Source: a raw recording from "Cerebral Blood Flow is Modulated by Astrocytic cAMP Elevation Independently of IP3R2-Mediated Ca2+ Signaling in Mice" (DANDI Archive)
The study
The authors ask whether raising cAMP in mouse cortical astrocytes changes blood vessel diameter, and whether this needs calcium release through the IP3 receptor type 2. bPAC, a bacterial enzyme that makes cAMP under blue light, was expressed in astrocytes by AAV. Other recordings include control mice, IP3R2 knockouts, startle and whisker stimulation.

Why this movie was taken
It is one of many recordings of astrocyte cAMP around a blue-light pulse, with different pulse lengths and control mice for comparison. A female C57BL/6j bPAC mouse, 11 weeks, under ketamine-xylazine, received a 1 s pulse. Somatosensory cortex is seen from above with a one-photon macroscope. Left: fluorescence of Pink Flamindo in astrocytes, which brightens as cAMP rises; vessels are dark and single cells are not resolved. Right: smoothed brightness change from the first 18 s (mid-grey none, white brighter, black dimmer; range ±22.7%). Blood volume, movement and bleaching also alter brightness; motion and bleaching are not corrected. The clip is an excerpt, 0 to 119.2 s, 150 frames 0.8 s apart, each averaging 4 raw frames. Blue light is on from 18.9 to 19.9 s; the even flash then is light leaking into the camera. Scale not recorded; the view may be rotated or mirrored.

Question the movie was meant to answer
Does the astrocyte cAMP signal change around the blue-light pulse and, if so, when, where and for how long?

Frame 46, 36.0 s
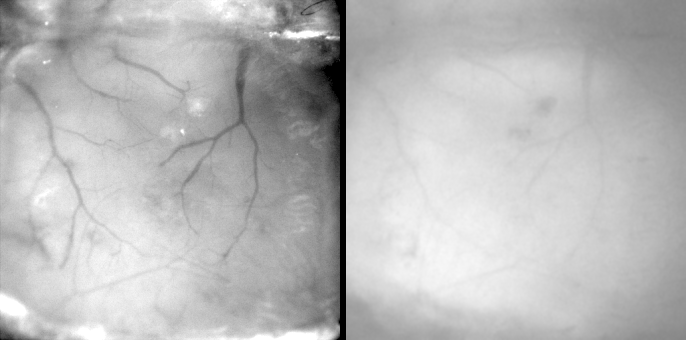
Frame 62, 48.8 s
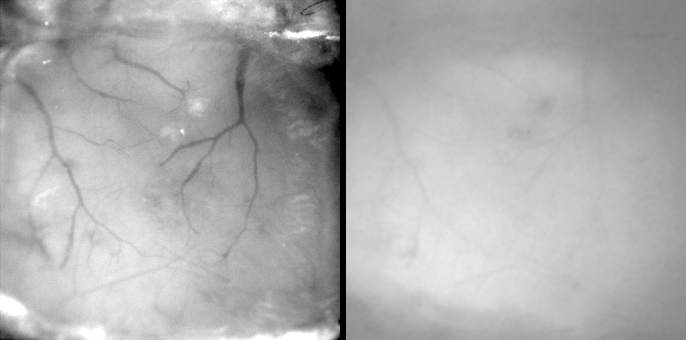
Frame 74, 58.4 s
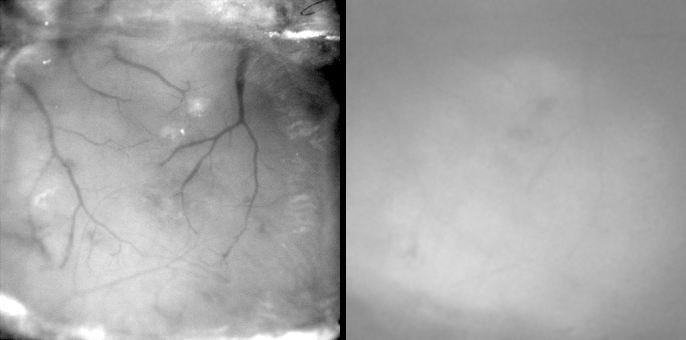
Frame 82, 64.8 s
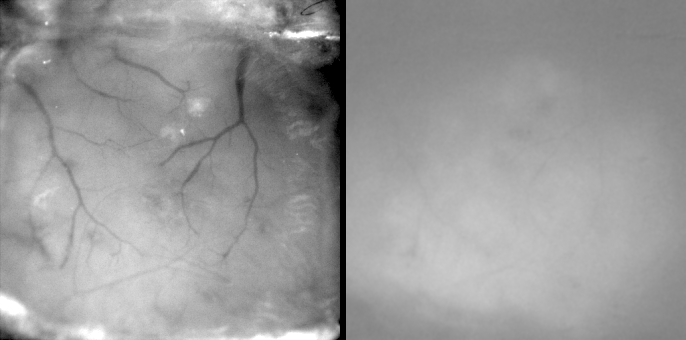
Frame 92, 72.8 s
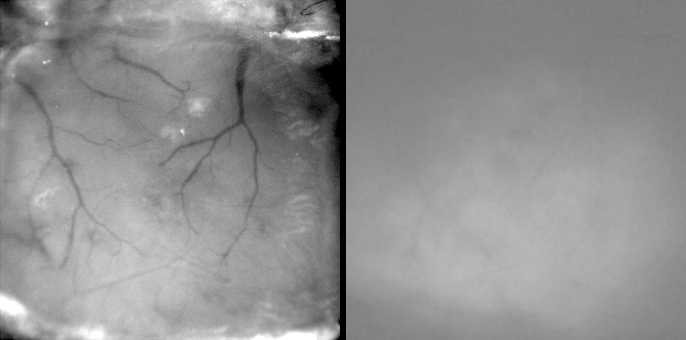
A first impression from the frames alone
How long the cAMP reporter stays raised is not set by how high it peaked, and the regions change rank. Seen in the frames: the lower-left cortex is strongest early, but by about 73 to 81 s the strongest remaining signal lies in the lower-central to right cortex. The upper left empties early although it peaked higher than the lower right (notes: about 15% against 13%). Each area fades in place with no front. A proportional sensor with one shared clearance rate would scale every region together, so this needs regional clearance, regional residual bPAC activity, or cAMP hidden above the sensor ceiling. The earlier notes say a second 1 s recording from this mouse repeats the pattern, which argues against a chance blood-volume swing.

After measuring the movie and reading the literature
Brightest astrocyte cAMP areas are not always longest lasting
After a blue-light pulse that makes mouse brain astrocytes produce the messenger cAMP, some areas that light up more fade sooner than areas that light up less, in all five recordings (three mice) examined; why the areas differ is not settled.

The cause is untested: there is no expression map, clean light map, phosphodiesterase block or blood channel, and only one mouse has two pulse lengths. What is seen is firmer.

A one-second blue pulse raised astrocyte cAMP signal across the exposed cortex, which then faded at different rates in different places. In the main movie the upper left peaked at 16.4% and halved in 34 s; the lower right peaked at 15.3% and took 59 s. Upper left falls below lower right at 42 s, and lower left does so at 76 s, by margins far above a pre-pulse scatter of 0.13 points. Across the field, 16% of tile pairs that differ at peak later reverse; 8 to 16% do in all 5 of 5 bPAC movies from three mice. This is a minority, and half-time still correlates with peak (0.28 to 0.65), so peak is a poor guide to duration, not an irrelevant one. The fluorescence panel gives the same flips, so smoothing and clipping of the change map did not make them. Motion was at most 0.15 px.

Half-time maps from three recordings of this mouse correlate at 0.98 or better. The named lower-left flip recurs in both other recordings, but upper left peaks above lower right in neither. The preset squares flip in one of two other mice. The control mouse shows only the flash and near-uniform drift, so blood or bleaching is unlikely.

The first reader offered regional clearance, residual bPAC activity or cAMP above the sensor ceiling. A fivefold shorter pulse gave peaks like the main movie's but half-times 1.6-fold shorter. At matched sensor levels the fall took longer after 1 s in 351 to 379 of 376 to 380 tiles under every correction tried. Simple first-order clearance does not predict this; saturable clearance fitted better. I infer a sensor near its ceiling, uneven cAMP load and saturable clearance.

Several results count against certainty. The 200 ms peaks were only 0.55 to 0.78 of the brighter 1 s recording, so the ceiling is not fully reached. Two 1 s recordings differ in gain without explanation. Local clearance fits almost as well as local load. The control's light map follows peak better than duration. Depth mixing and recording order are not excluded.

The source paper was not available. The nearest opened paper, PMC5544736, already shows that peak and duration depend on light duration with this sensor and enzyme in cells. What remains is the regional mismatch in living cortex, mainly a caution against using peak brightness as a measure of cAMP exposure.

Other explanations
Regional clearance capacity: not excluded; saturable local clearance fits nearly as well as local load (0.64 v 0.59). Purely first-order local clearance is disfavoured by dose-dependent fall times. About 0.25 as main cause.
Slow bPAC shut-off: surely contributes (bPAC-evoked currents halve in about 10 s), but a fixed shut-off predicts similar tails after both pulses. About 0.05 alone.
Depth or cell mixing: layers with different loads could stretch the fall, more so at 1 s if photoactivation is non-linear. Not excluded; about 0.1.
Gap-junction spread of cAMP: untested; about 0.03.
Blood volume, bleaching, drift: control shows only near-uniform slow fall after the flash; a blood effect would need to hide several per cent in the upper left at 76 s and vanish by 119 s. Under 0.05; no blood channel.
Display clipping or projection: excluded for the flips, which are in the left panel too.

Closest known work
NEAREST, PMC5544736 (opened): Pink Flamindo with bPAC in HeLa cells; peak and duration both depend on light duration; cAMP Kd 7.2 uM; also two-photon imaging in cortical astrocytes with forskolin plus IBMX. Same sensor and enzyme, same dose-dependent duration. Left as new: the spatial mismatch of peak and duration in intact cortex, and slower fall at matched sensor level after the longer pulse (one mouse).
PMC8522238 (opened): longer light gives larger, longer cAMP-evoked currents in neurons; amplitude can be saturated; bPAC currents halve in 10 s. No map.
PMC3169605 (opened): phosphodiesterases differ in KM and saturate at different cAMP levels in HEK293 cells. Makes saturable clearance expected; no tissue map.
PMC10487464 (opened): macroscope and blue LED method for astrocyte calcium; authors include Vittani and Hirase as cited; not cAMP.
PMC12554215 (opened): another photoactivated cyclase in cortical astrocytes; the passages returned gave no duration result.
PMC9858506 (abstract only): regional cAMP heterogeneity in intact heart.

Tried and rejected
LED map from the flash in bPAC movies: rejected; rising cAMP overlaps the leak and gives negative values in most movies. Baseline brightness as predictor of duration: Spearman -0.09. Constant time shift between pulse lengths: rejected. Script failed on a syntax error; rerun in a check. The model could not separate load from clearance. Fine-scale structure: absolute size falls with the signal, so no new sharp structure appears late. 'Peak does not matter': rejected, correlation is positive in 5 of 5 movies.

